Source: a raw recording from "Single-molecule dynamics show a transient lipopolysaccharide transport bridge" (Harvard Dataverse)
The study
The authors follow single dye-labelled subunits (LptA, B, C, D or E) of the machine that carries lipopolysaccharide (LPS) from the inner to the outer membrane of bacteria, inferred to be live Escherichia coli.

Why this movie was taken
It is one of several recordings of labelled LptB, the cytoplasmic ATPase of the inner-membrane complex, with or without an LpxC inhibitor, which blocks LPS synthesis. This one is treated (inferred from the file name; compound, dose and duration unknown). The subunit is inferred from strain numbers; tag and dye are unknown. Single-molecule TIRF lights only the side of each cell next to the coverslip. Grey is LptB; cell outlines are not shown. There are 150 frames, 0.50 s apart, 0 to 74.8 s, from the start of a 200 s recording. No stimulus is given during filming. A spot-rich 30.7 µm square was cropped and enlarged to 0.080 µm per pixel, lightly smoothed, with one static background subtracted and fixed contrast; the brightest objects saturate. Bleaching and drift are not corrected. Spots can vanish by bleaching, blinking or leaving the lit zone; some may be dye on the glass. Brightness and spot counts cannot be compared between movies.

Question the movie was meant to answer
How long do LptB spots last, and do they stay in place or move, when LPS synthesis is inhibited?

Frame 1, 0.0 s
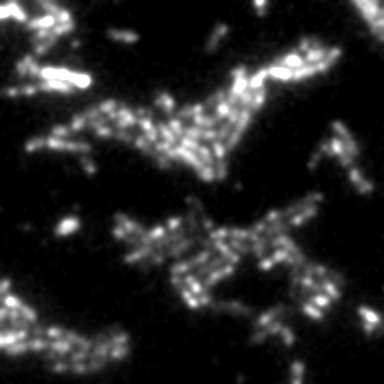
LptB is the motor of the LPS export machine. In E. coli, two LptB subunits bind the inner-membrane proteins LptF and LptG on their cytoplasmic side, and their ATP hydrolysis lifts newly made LPS out of the inner membrane. LptC and LptA then form a protein bridge across the periplasm to LptD-LptE, which inserts LPS into the outer surface. LptD-LptE, like many outer-membrane proteins, is expected to move very little, so LptB in a complete bridge should stay put, whereas LptB in an unbridged complex could diffuse in the inner membrane, and LptB not bound to LptFG could move through the cytoplasm faster still. LpxC catalyses the first committed step of lipid A synthesis, so its inhibition should starve the transporter of cargo; the test is whether LptB then remains anchored.

At the start, labelled LptB is abundant in rod-shaped cells, most of them packed side by side in rafts. It forms many blurred puncta and short streaks over a fainter haze, which may be mobile or out-of-focus molecules. Signals this dense probably overlap, so a punctum need not be one LptB. A few very bright cells or patches could be heavily labelled or damaged cells, or trapped dye. One frame cannot yet separate anchored from moving LptB.

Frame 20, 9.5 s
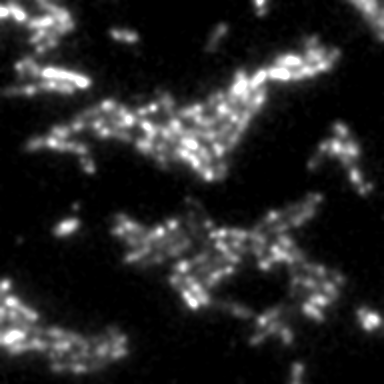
LptB now looks like a mixed population: some of it holds its place for seconds while the rest redistributes within cells that themselves stay still. In the large upper raft, puncta at several sites remain from start to end, as does the bright pair at the lower edge of the central raft, as expected if some LptB sits in complexes tethered to the outer membrane. Between these sites the pattern reshuffles within a second or two. One thin, dim cell below the central raft shows a bright spot at about 3 s that has faded by 6.5 s, and a small punctum appears at the upper raft's edge at about 6.5 s while a neighbouring patch dims.

Inner-membrane diffusion could carry unbridged complexes several hundred nanometres in this time, so it probably contributes, but blinking, bleaching and changing overlap could produce the same flicker. A persistent site may also exchange molecules, so it does not prove that a single LptB stayed bound. With no untreated comparison here, none of this can be assigned to LpxC inhibition.

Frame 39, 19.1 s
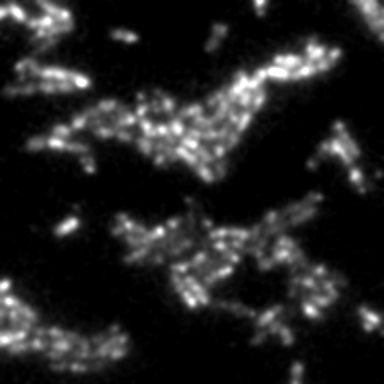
LptB sites are now separating by how long they last. In the left half of the upper raft, one punctum stays near its brightest until about 17 s, then drops within about a second to a weaker spot that is still in place at 19.1 s, while a neighbour about 1.5 µm away stays through the whole interval. A sudden fall that leaves signal behind suggests that more than one labelled LptB contributed. Some was then lost by release, bleaching or a shift out of the lit zone, and no continuous path away from the site can be followed.

The bright spot at the central raft's lower edge falls by about half between 14.1 and 15.1 s, stays low for some 3 s, and is bright again in the same place at 19.1 s. Bleaching cannot restore signal, so labelled LptB probably returned to the site, although blinking or overlap could mimic this. Its earlier persistence did not mean an unchanging cluster.

The longest-lasting sites fit LptB held in bridged complexes, or slow exchange at a favoured place. Some LptB therefore seems to stay confined for many seconds in these presumably inhibitor-treated cells, but whether LPS depletion shortens that binding cannot be judged here.

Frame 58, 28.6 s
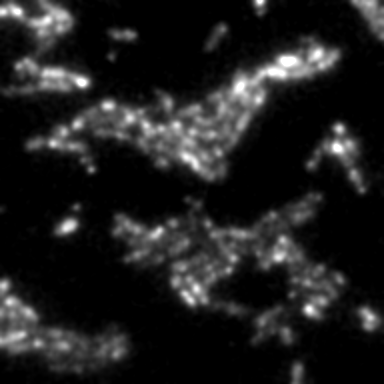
LptB keeps redistributing among sites inside stationary cells, while a smaller set of sites now outlasts the whole interval. In the left part of the central raft, one punctum holds its position with fluctuating brightness from 19.1 to 28.6 s, and so does a site at the lower edge of the raft to its right. Sites that last this long fit LptB held by an outer-membrane bridge, though replacement of molecules at a favoured place would look the same.

Along the lower edge of the upper raft, LptB signal is shorter-lived. A spot at the tip is bright at about 22 to 24 s and weak by 25.6 s. Further in, a site bright at 20.6 to 22.1 s has faded by 28.6 s, while signal about 1 µm away strengthens from 27.1 s. That could be LptB diffusing between sites, but no path connects them, so independent arrival, blinking or bleaching is equally possible. Several regions are also dimmer overall, probably from bleaching, which will shorten apparent lifetimes.

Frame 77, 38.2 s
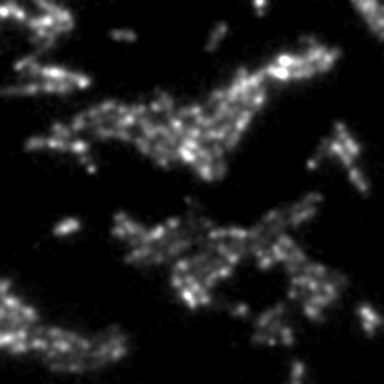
LptB sites now end, and begin, in abrupt steps. In the left half of the upper raft, a punctum present since the start of the movie is lost within about 1.5 s near 36 s, and the long-lived site on the right of the central group's lower edge falls to half by about 31 s. In the small cluster to the right, a dim cell end brightens in place at about 31.6 s and stays bright, probably because labelled LptB was captured there, although blinking could do the same. The central raft's left punctum is still in place, about 19 s after 19.1 s.

Near the lower tip of the upper raft, a bright LptB streak weakens after 30.1 s, then its inner end brightens again from about 36 s, so labelled LptB probably arrived there. About 2.5 µm away, a durable punctum brightens until about 33 s and is slightly weaker by 38.2 s.

In the thin cell below the central raft, LptB shifts as a whole. Between about 35.6 and 36.6 s the spread-out signal falls in the half nearer the raft and roughly doubles in the other half, where it forms a bright spot by 36.6 s. That is more than one molecule being captured: much of the cell's visible LptB has redistributed, or the cell has tilted in the lit zone.

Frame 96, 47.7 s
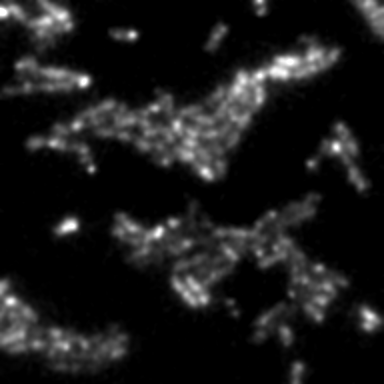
The thin cell below the central raft now loses most of its visible LptB. Its bright spot persists to about 41.7 s while the fainter signal along the cell disappears. By about 43 s roughly a third of the earlier signal is left, and by 45.7 to 47.7 s only a few dots remain, changing position within half a second. Other cells lose far less over the same period, so ordinary bleaching is an unlikely cause. The cell may have lifted out of the lit zone, or its envelope may have failed and let LptB escape; the LptB signal alone cannot decide.

Elsewhere LptB leaves and returns to the same places. In the left arm of the upper raft, one bright punctum weakens after 38.2 s, flickers and is lost by about 41.2 s, but the small one at the arm's tip, about 2 µm away, persists throughout. At the raft's lower edge a strong site fades between 39.7 and 41.2 s, while the nearby tip peaks around 40 s, dims, then brightens again by 47.7 s. Two cell ends above this raft also regain a bright punctum, an isolated short cell from about 41 s and a cell in the group to its left from about 44 s. Repeated LptB arrival would explain this, though blinking or overlap could mimic it.

The central raft's left punctum has now been occupied for about 29 s.

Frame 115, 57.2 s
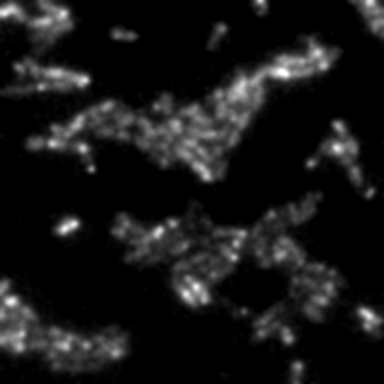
LptB keeps both a fast, shifting population and a few durable sites, and the contrast is clearest where loss is abrupt. In an isolated short cell above the upper raft, the polar punctum that had returned at about 41 s weakens after 48.2 s and is gone by 50.7 s while the cell's fainter LptB remains, as expected for bleaching, blinking or release from a binding site.

In the upper raft's neck, one site is bright until about 51 s, dims, flickers back at 52.7 s and is lost by 53.7 s, as another about 1.3 µm away, at the base of the right-hand arm, brightens until about 55.7 s. LptB could have diffused between them, but no path shows this. A punctum on the raft's upper edge brightens for about 3 s, from 50.2 to 52.7 s, before weakening.

The lower tip dims by 52.7 s and regains signal at 57.2 s, strengthening the case for repeated LptB arrival at a favoured place. The small punctum at the tip of the left arm and the central raft's left punctum, about 38 s after 19.1 s, both hold their positions. They remain the best candidates for bridged or locally exchanging LptB.

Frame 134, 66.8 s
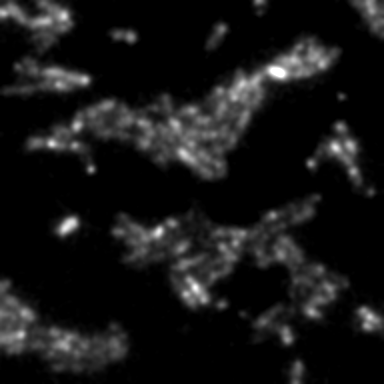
LptB keeps returning to the same few places while neighbouring sites turn over within seconds. In the isolated short cell above the upper raft, a polar punctum reappears at about 62 s at the pole where one was lost near 50 s, and it is still there at 66.8 s. Bleaching cannot do that, so labelled LptB was probably captured again at that pole, although a blinking dye would look similar.

At the base of the upper raft's right-hand arm, the signal stays in place throughout, flickers, and is brighter at 66.8 s than just before. Arrival of more LptB, blinking or cell overlap could each contribute, and the site shone over a wider area early in the movie, so this is a recovery rather than steady filling.

Less than 2 µm away, a second site in the arm is bright around 59 to 61 s and then weakens, and one in the neck peaks at 60.2 to 62.2 s before fading. On the raft's lower edge, a site peaks near 64 s and has dropped sharply by 65.3 s, as the tip dims too. Release, bleaching or blinking would each fit these losses.

The central raft's left punctum has now lasted about 48 s. A faint spot away from any visible cell peaks near 65.8 s, possibly dye landing on the glass, so a sudden, stationary spot need not be LptB binding.

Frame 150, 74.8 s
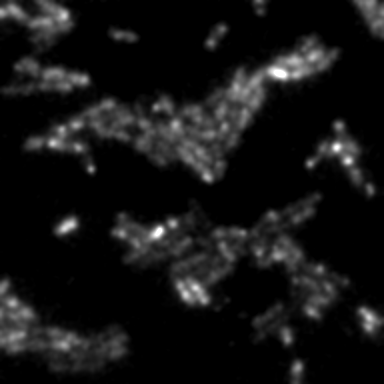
LptB at the base of the upper raft's right-hand arm behaves as several overlapping molecules rather than one fixed site. Its signal is drawn out at 68.3 s, resolves into two neighbouring puncta at 69.3 s, dims by 72.3 s and is bright again at 74.8 s. Exchange or short local movements of LptB probably explain this, though blinking could contribute.

The raft's lower tip recovers at 68.3 s, flickers and is bright at the end, while the site further along that edge fades after 69.3 s. In the isolated short cell above the raft, the polar punctum is lost by 70.8 s, its second loss within about 20 s. In the small cluster to the right, one site persists as a neighbour weakens and another, about 1.3 µm away, strengthens. The off-cell spot is gone by 68.3 s, so non-cellular signals can be brief too.

The central raft's left punctum, fluctuating but in place, has lasted about 56 s without ending, and the small punctum at the tip of the upper raft's left arm has held its place since the first frame. Some LptB sites therefore outlast this clip despite presumed LpxC inhibition. Whether single bridged complexes or exchange sustains them, and whether inhibition changes binding, remains open at this labelling density.

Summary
LptB is the ATPase that drives LPS out of the inner membrane. When its complex is bridged to LptD-LptE in the outer membrane, whose proteins recover no bleached signal in two minutes in other work (PMC11912417), it should stay put; unbridged, it should diffuse. Over 74.8 s, neighbouring cells stayed still while LptB behaved as a mixture. Much of it rearranged among sites within seconds, and several sites lost and regained signal: a polar punctum in an isolated short cell was present to about 28 s, from about 41 to 50 s and from about 62 to 70 s, and the upper raft's lower tip flickered throughout. Other sites lasted far longer. The small punctum at the tip of the upper raft's left arm stayed in place for the whole movie, and the central raft's left punctum from 19.1 to 74.8 s, and for nearly all the time before. Fluctuating brightness, and the splitting of one signal into two puncta at 69.3 s, suggest that several LptB molecules overlap or exchange at such places. One thin cell lost most of its LptB between about 36 and 43 s. Elsewhere LptB signal fell slowly, by about 40% in all, probably mainly by bleaching.

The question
This movie answers it partly. With presumed inhibition, LptB sites last from about a second to the full 74.8 s, and the longest stay in place. Pattern changes within a second or two suggest a mobile fraction; the nearest thing to a visible path is a bright patch shifting about half a micrometre along the thin cell between about 3 and 5 s. Site persistence is not residence time: exchange lengthens it, whereas bleaching and blinking shorten it. Two untreated recordings from the same dataset also contain stationary and changing spots, but their LptB pattern resembles itself less after 50 s (correlation about 0.4, against 0.8 to 0.9 in four treated recordings, in regions of similar brightness). So there is no sign here that inhibition makes the LptB pattern more changeable. This does not show tighter binding, because dense, freely moving LptB would also draw steady cell-shaped signals. In other work, blocking LpxC led to loss of LptA and LptD, interpreted as bridge disassembly (PMC8727689); whether LptB is released from bridges in these cells stays open.

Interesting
First, some sites, notably the central raft's left punctum, stay bright while surrounding LptB dims, and the isolated cell's pole is refilled twice. Unbleached LptB from the cell's unlit side may replenish them. Moderately sure of the contrast, unsure of the cause; photobleaching one site and measuring recovery, with a fixed-cell control, would test exchange.

Second, durable puncta sit at the ends of slender cells, including the upper raft's left arm (0 to 74.8 s) and the small right-hand cluster, where one end brightens at 31.6 s and stays bright. LptB might be retained near poles, where little or no new outer-membrane protein is inserted (PMC11912417), or geometry may concentrate signal. Low confidence; map spots against membrane-stained outlines and a freely diffusing membrane protein.

Third, in the thin cell below the central raft, puncta come and go until about 35 s. The spread-out LptB then gathers toward the far half within about a second at 36 s, and by 43 s only about a third of the signal is left, as a few shifting dots. No other cell region does this. The cell may have lifted off the glass, or its LPS-poor envelope may have failed. Sure of the loss, low confidence in the cause; a membrane stain with a dye that enters only leaky cells would tell.

